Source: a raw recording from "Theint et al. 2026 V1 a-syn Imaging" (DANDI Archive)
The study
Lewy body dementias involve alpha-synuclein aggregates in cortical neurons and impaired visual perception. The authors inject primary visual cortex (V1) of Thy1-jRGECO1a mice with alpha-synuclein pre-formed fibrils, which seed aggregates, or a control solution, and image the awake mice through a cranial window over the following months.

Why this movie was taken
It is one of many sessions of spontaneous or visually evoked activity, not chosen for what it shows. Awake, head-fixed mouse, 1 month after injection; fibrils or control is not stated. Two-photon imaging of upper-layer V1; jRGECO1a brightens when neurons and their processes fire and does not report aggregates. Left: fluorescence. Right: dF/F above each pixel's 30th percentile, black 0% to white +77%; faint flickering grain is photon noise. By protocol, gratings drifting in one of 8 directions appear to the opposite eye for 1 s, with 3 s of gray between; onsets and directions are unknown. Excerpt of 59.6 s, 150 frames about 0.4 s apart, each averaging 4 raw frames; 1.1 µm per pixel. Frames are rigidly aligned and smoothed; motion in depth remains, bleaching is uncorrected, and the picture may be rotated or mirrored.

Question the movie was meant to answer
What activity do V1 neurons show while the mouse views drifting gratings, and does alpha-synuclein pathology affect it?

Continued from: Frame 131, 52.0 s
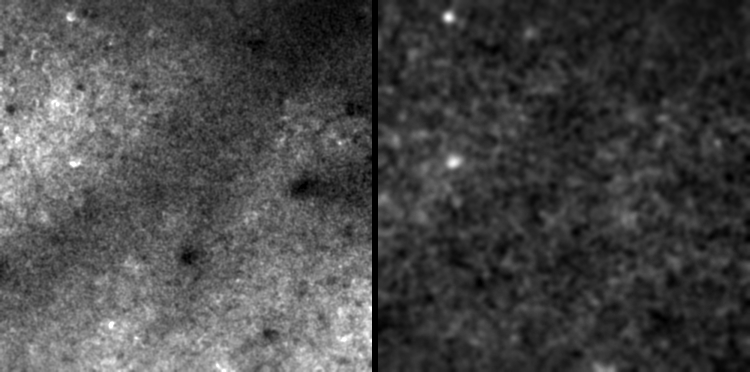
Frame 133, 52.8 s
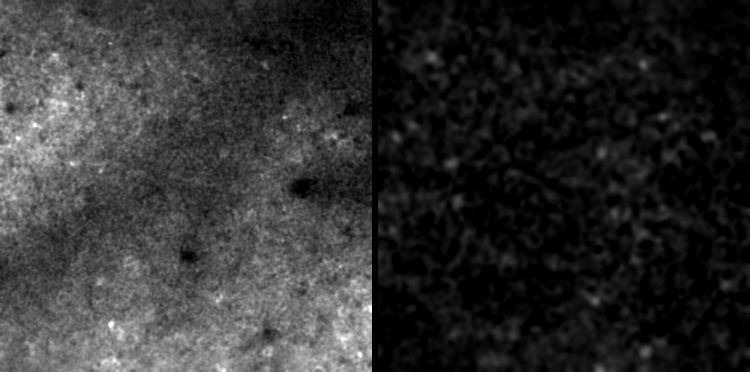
The two cells that stood out at 52.0 s part ways. The ring-shaped cell is lost within 0.4 s, which a single burst allows because jRGECO1a in these mice halves its signal in under 0.2 s [PMC6181368]. The cell in the densely labelled region stays as bright at 52.4 s, so it probably keeps spiking, then drops to a faint residue by 52.8 s. The elongated edge structure follows nearly the same course, lit through 52.4 s and dimmer by 52.8 s. About a second of activity in both matches the length of a grating.

A few other neurons may have fired weakly. A compact source near the lower dark gap appears at 52.4 s and is only a faint patch by 52.8 s, while a dim spot near the dense-region cell persists throughout.

Neuropil stays raised at 52.4 s and collapses by 52.8 s, together with the two responsive cells. The end of a shared visual response explains this without a change in focus.

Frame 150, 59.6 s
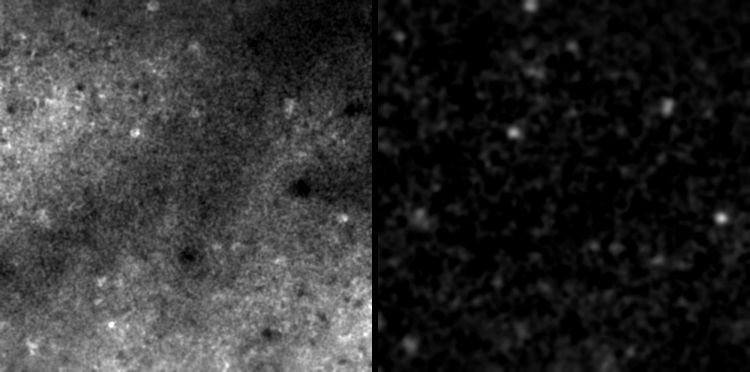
Neurons keep firing sparsely with changing membership through the end of the excerpt. At 54.0 s neuropil dF/F is raised, most strongly along one edge, and at 54.4 s about ten cells are lit, the brightest being one at that edge and a ring-shaped cell beside a small dark gap. By 55.2 s the neuropil rise is gone. The ring cell is still lit, together with another ring cell and a cell below the dark vessel, and fades steadily to 56.0 s, as after a train of spikes. This local rise falls between stimulus responses, so it is probably internal synaptic drive.

The cell below the vessel fires repeatedly: it peaks at 55.2, 56.8, 57.6-58.0 and 59.2 s and dims between, about once every 1-1.6 s, much faster than the stimulus cycle. The ring cell also returns weakly at 57.2 s, when a bright new cell appears above the lower dark gap. By 59.6 s mostly different, scattered cells are lit.

The elongated edge structure brightens once more at 55.6-56.4 s. It has now done so on every 4 s step of the minute, about fifteen times. This structure and the neuropil are therefore probably driven by the gratings, while most single cells follow other inputs or only some gratings. This excerpt alone cannot show a synuclein effect.

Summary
Upper-layer V1 neurons fire sparsely, and part of the tissue follows a 4 s rhythm. Spiking admits calcium, jRGECO1a brightens, then clearance and unbinding dim it within a few tenths of a second (half-decay 0.11-0.18 s in Thy1-jRGECO1a mice [PMC6181368]). Through 59.6 s, single cells and small groups took turns. Clear transients include one cell at 24.8-25.6 s, a ring-shaped cell beside a small dark gap at 30.4-31.2 s and one near the dark vessel at 42.8-43.6 s. About ten cells rose together at 2.8, 7.2, 17.2, 23.6 and 43.6 s, and up to seventeen at 33.6, 38.4 and 40.0 s. From about 32 to 40.4 s activity was roughly doubled (about ten lit sources per frame against five) and one cell stayed lit from 34.0 to 36.4 s; the whole field then fell to its minimum at 41.6 s and recovered. Neuropil rose across the field about every 4 s (for example 20.0, 28.0, 32.4, 36.4, 40.0 and 52.0 s), and an elongated edge structure brightened on each of 15 cycles.

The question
Partly for activity, not at all for pathology. Field-wide fluorescence has a 4.05 s rhythm, the period of the stimulus protocol. It is also present in two of three other grating recordings of the study, one from this mouse, and absent from two made without gratings. It scales with tissue brightness, which argues against light from the screen, and vessel gaps show no such rhythm, which argues against large movement in depth. The simplest reading is that V1 neuropil responds to the gratings, as known for layer 2/3 [PMC5519560], with the edge structure responding to each and one cell in the densely labelled region to some (8.0, 40.0, 44.0 and 52.0 s). Movement or arousal triggered by each grating could contribute. Most cells show no such locking. Without onsets or directions, tuning cannot be measured. Treatment is unstated, aggregates are unlabelled and there is no control, so neither a synuclein effect nor its absence can be inferred.

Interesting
1. Firing doubled from about 32 to 40.4 s and the edge structure stopped darkening between its responses; the field then dropped below baseline by 41.6 s. Running or arousal followed by a pause is plausible, but a slight change of focus in this period is not excluded. Confidence in the higher activity is good, in its cause low. Recording running and pupil size with a calcium-insensitive fluorophore would separate these.

2. A compact spot is bright in fluorescence throughout, with only weak dF/F. It could be indicator stored in lysosomes, as reported for jRGECO1a [PMC4846379], autofluorescence, or a cell with high calcium. Its persistence is clear; its identity is not. Spectral imaging and lysosomal and phospho-synuclein staining of the same site would separate these.

3. Neuropil follows the 4 s cycle more visibly than most cell bodies do. It may pool many inputs tuned to different directions, while each cell answers only a few. I am fairly confident of the rhythm, less of its being purely visual, since stimuli can also move the animal (sounds do, and those movements predict V1 activity [PMC9905016]). Aligning the recording to the stimulus log, with face video, would test this.

